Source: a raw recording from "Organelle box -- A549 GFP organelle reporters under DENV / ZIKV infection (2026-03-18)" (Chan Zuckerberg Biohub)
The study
Live A549 human lung adenocarcinoma cells, each well carrying one GFP-tagged organelle marker, were imaged in 3D every 6 hours on a spinning-disk confocal in two uninfected wells, one Dengue-infected well and one Zika-infected well per marker. The collection allows organelles to be compared across these conditions.

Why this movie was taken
It is one uninfected control field (well B2) of the TOMM70 set, which has 16 control, 8 Dengue and 9 Zika fields; it was not chosen for what it shows. Left panel: GFP-tagged TOMM70, a mitochondrial outer membrane marker, as a maximum projection that may not span the cells' whole depth; shown at reduced size with gamma 0.7 and fixed contrast, and the brightest parts can saturate. Right panel: label-free phase of the same field, one plane, reconstructed from brightfield. There are only 4 frames, at 0, 6, 12 and 18 h after the first frame; 0.353 µm per pixel. Cells can move, divide or detach unseen between frames. No bleaching, drift or focus correction was added. Fields of one well may overlap. Nuclei and plasma membranes have no marker shown.

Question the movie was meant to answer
Without virus, what do the mitochondria and the cells look like, and does their appearance, arrangement or number change over 18 h?

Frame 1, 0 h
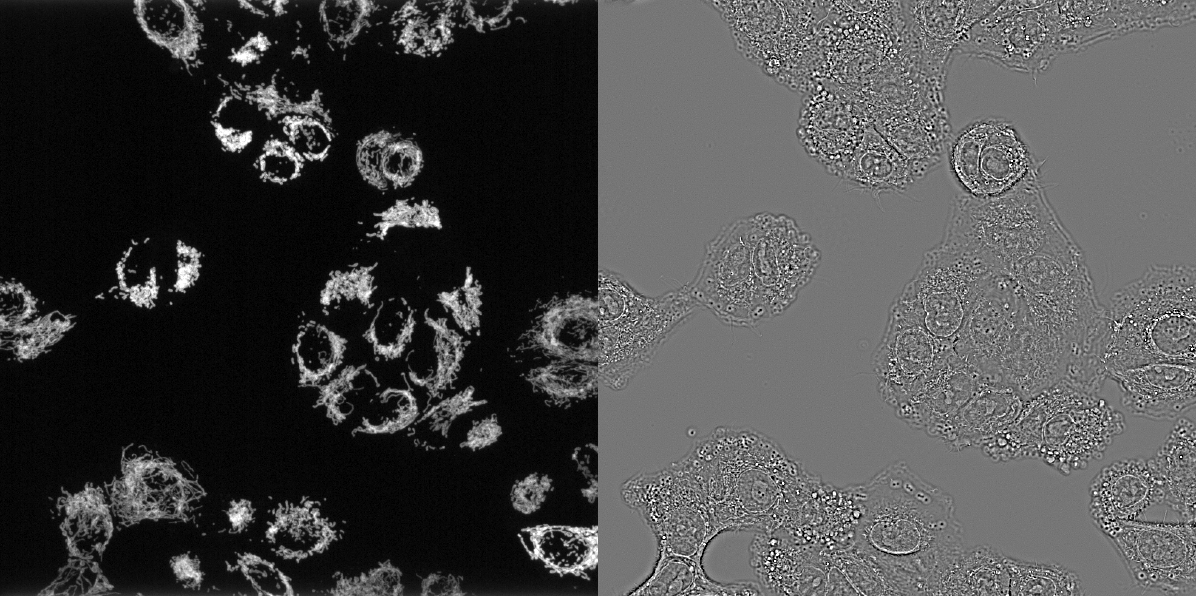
These A549 cells are lung carcinoma epithelial cells that grow as cohesive islands, here covering about 56% of the field, and still have open substrate to spread into. TOMM70 is an outer-membrane receptor that helps hand newly made proteins to the import machinery, so its GFP tag outlines mitochondria but does not report their membrane potential or ATP output. Mitochondria are known to move along microtubules and to be remodelled continually by fusion and fission. Flaviviruses can alter this balance; in A549 cells Dengue impairs fusion (PMC4696832). This uninfected field therefore shows how much variation and change occurs without virus.

At the start the mitochondria gather around the nuclei, leaving nucleus-shaped voids, while the thin spread margins visible in phase hold few. Their form differs between neighbours: cells at the lower left carry long, interwoven threads, whereas several cells in the upper island, and a left-hand pair tethered to its neighbour only by a thin bridge, hold short rods and granules packed into bright crescents or rings. Uninfected cells therefore already span connected to fragmented forms, perhaps reflecting cell-cycle stage or stress. Marker level alone does not explain it, because a cell at the lower right edge is nearly as bright as the rod-bearing cells yet carries long threads around its nucleus; in the brightest clumps, projection and saturation could hide threads. Most cells are flat and attached. One compact, rounded body above the central island contains two nested nuclei and looping mitochondria, possibly two overlapping cells, recent daughters, or one cell enclosed in another.

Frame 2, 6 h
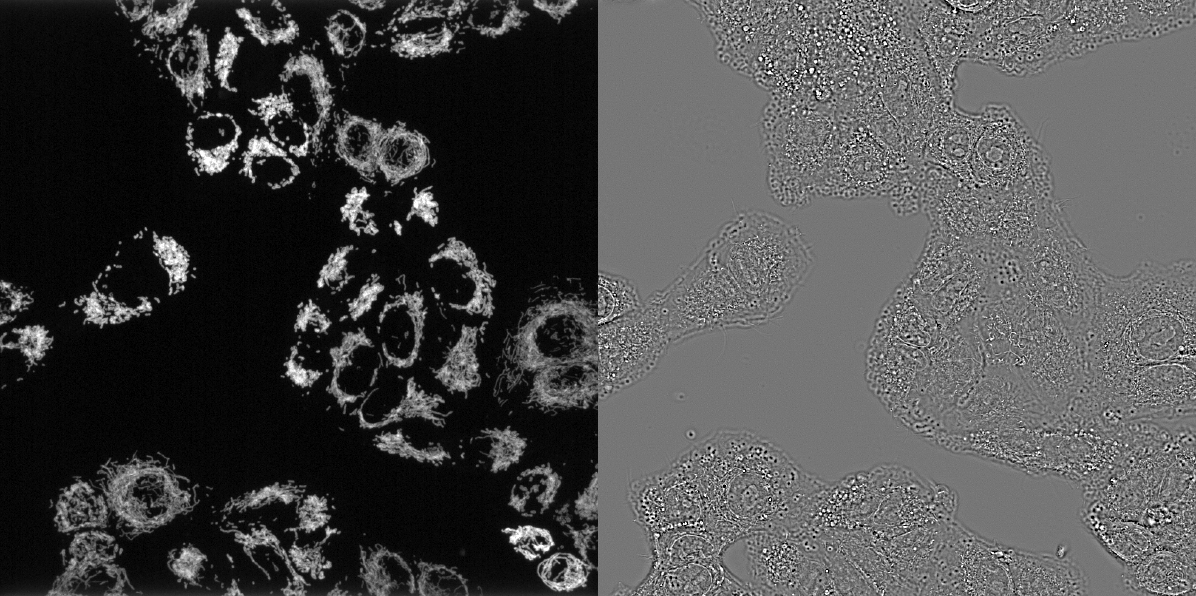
The A549 cells spread and closed gaps between islands while several of them probably divided. In phase, cell cover rises to about 64% of the field: the upper and central islands now form one continuous sheet, a gap beside the lower right cells has closed, and the left-hand pair has a wide junction with its neighbour. Crawling probably drives most of this.

Mitochondria report the likely divisions. On the free margin of the central island, a ring-bearing cell and a clump-bearing cell have each been replaced by two cells with nuclei side by side and mitochondrial clumps on their far sides, the mirror arrangement expected of sisters. Below the former compact body, one clump has likewise become two. At the lower right, the bright threaded cell is replaced by two smaller bright cells with similar TOMM70 totals, one wrapped in long looping threads. Mitochondria are known to fragment in mitosis and re-form a fused network by the end of cytokinesis (PMC8595210), which fits those threads, although migration cannot be excluded.

The compact body has opened into two flatter cells, each with threads around its own nucleus, which help bridge the islands; overlapping cells or daughters respreading fit better than lasting enclosure. Elsewhere form looks conserved: the probable same upper-island cells keep short rods and granules.

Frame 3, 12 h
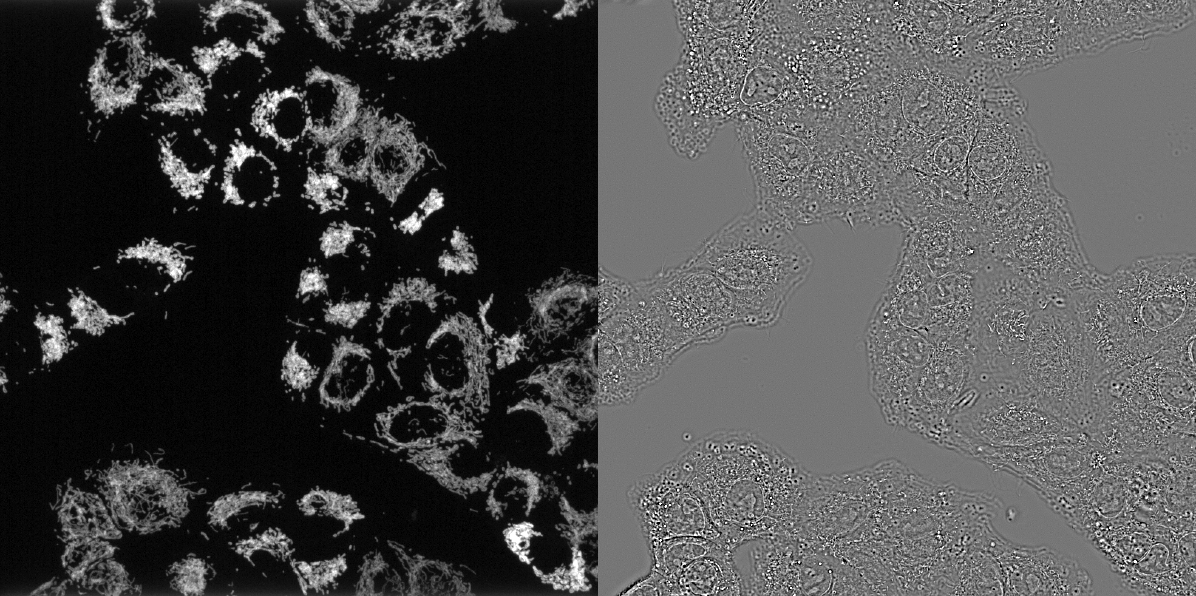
The A549 sheet keeps closing gaps while cells rearrange within it, now covering about 71% of the field. In phase, the left-hand group now meets the lower edge of the upper island, and cells have filled most of the notch at that island's right side. Crawling and spreading margins probably do this; open substrate remains between the central and lower groups.

Inside the cells, mitochondria are redistributed more clearly than remodelled. In the left-hand group, clumps that flanked one large, nearly empty area now form a crescent along one nucleus and a separate cluster in the neighbour, probably through microtubule transport and cell or nuclear movement. These clusters send out a few longer threads, hinting at modest elongation. The two brightest cells at the lower right, probably sisters, stay side by side, but their looping threads have given way to a dense clump and a crescent. Packing in the flattening cells may hide threads there, so this need not be fragmentation.

Short-rod cells in the upper island and thread-rich cells at the lower left persist, supporting stable cell-to-cell differences, although six-hour gaps make individual identities uncertain. Two bright, closely apposed clumps below the thread-rich pair together hold about as much TOMM70 as one neighbouring cell, so they are more likely one cell's mitochondria drawn into two lobes than two new daughters; phase shows no rounded dividing cell there.

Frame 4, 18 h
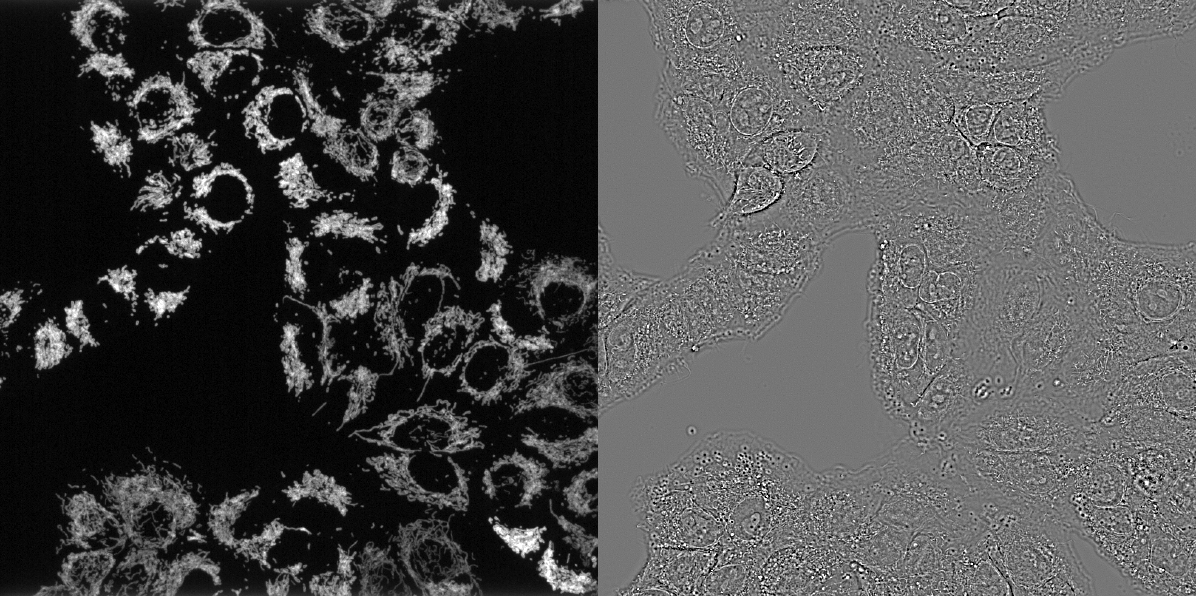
The A549 sheet has nearly finished joining its islands and covers about 78% of the field: in phase, the central island now meets the lower group, and the left-hand group has a broad junction with the upper island, leaving an enclosed-looking inlet of open substrate.

Two compact, sharply outlined cells now sit side by side where the left-hand group joins the upper island, each holding a small tuft of short threads. The tufts match in area and TOMM70 content, so they are probably daughters respreading after an unseen division, though crowding or partial detachment could round cells too. Three compact cells at the upper island's right, with dim threads wrapped into rings, and one flatter threaded cell beside them now occupy the place of the thread-rich pair. Their similar marker level suggests at least one of the pair divided, but who came from whom is unclear.

In the central island's edge cells, mitochondria form bars between elongated nuclei and the free margin. They already lay on that outer side as more compact clumps, so the cells probably stretched along the edge while keeping this polarity. Deeper in the island, several flat cells extend unusually long, thin threads. Short-rod and threaded cells still coexist, without a field-wide shift toward fragmentation. Over 18 h, uninfected cells thus rearrange their mitochondria substantially, a baseline for judging infected wells.

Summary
A549 cells spread and crawl into open substrate, raising their cover from about 56% to 78% of the field in 18 h, while keeping mitochondria mostly near their nuclei, where microtubule transport, fusion and fission are known to set arrangement and form. At 0 h islands already held cells with long mitochondrial threads beside cells with short rods and clumps. By 6 h the upper and central islands had joined, and several single cells had been replaced by pairs: mirror-image clumps beside neighbouring nuclei in the central island, and two smaller bright cells at the lower right, probably daughters. A compact, nested body had opened into two flatter, thread-rich cells, after overlap or division. By 12 h the left-hand group met the upper island, and its mitochondria had shifted into separate crescents and clusters. By 18 h the central and lower groups had joined, compact cells, probably including new daughters, had appeared within the sheet, and mitochondria lay in bars between nuclei and the central island's free margin. No rounded metaphase cell or cleavage was caught, so division remains inferred. Throughout, outer-membrane TOMM70 showed where mitochondria were, not how well they worked.

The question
Partly answered. Uninfected mitochondria range from interwoven threads to short rods and dense clumps, usually in perinuclear rings or crescents (all frames). Their arrangement changes substantially: compare the left-hand group at 0, 6 and 12 h, and the central margin at 12 and 18 h. Both forms persist without field-wide fragmentation, although some central cells look more threaded at 18 h, and mean TOMM70 brightness within mitochondria falls by only about 8%. The cells stay mostly flat and attached, cover more substrate and form more mitochondrial clusters; the paired clumps at 6 h make division a likely contributor, with entry from outside possible. Three other uninfected fields also gained cover, by 18 to 26 percentage points, and one in this well shows a rounded dividing doublet at 6 h, so growth and spreading are part of the baseline. Six-hour gaps, projection and saturation prevent secure tracking or counting of mitochondria.

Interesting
1. Many bright cells hold short rods or clumps, whereas dimmer cells hold threads, especially at 0 and 6 h. The bright cell at the lower right is an exception, with long threads at 0 h and again in its probable daughters. High tagged TOMM70 might alter mitochondria, or dense packing might simply look brighter. The pattern is only suggestive, its cause uncertain. Test by sorting cells by GFP level and comparing an independent mitochondrial marker, including in untagged cells.

2. Edge cells of the central island keep mitochondria on the outer side of the nucleus, as clumps at 6 and 12 h and as bars at 18 h. They might support protrusion locally, be confined there by cell shape and nuclear position, or have kept the polarity of sisters separating after division. The arrangement is clear, its function speculative. Test with frequent imaging, microtubule and nuclear labels, kinesin inhibition and local ATP sensors.

3. Several central cells show unusually long threads at 18 h, as the sheet closes. Crowding or nutrient depletion could favour fusion, but cell flattening could merely expose existing threads. I have low to moderate confidence. Test by varying density and medium renewal separately, measuring connectivity in 3D and blocking mitofusins.

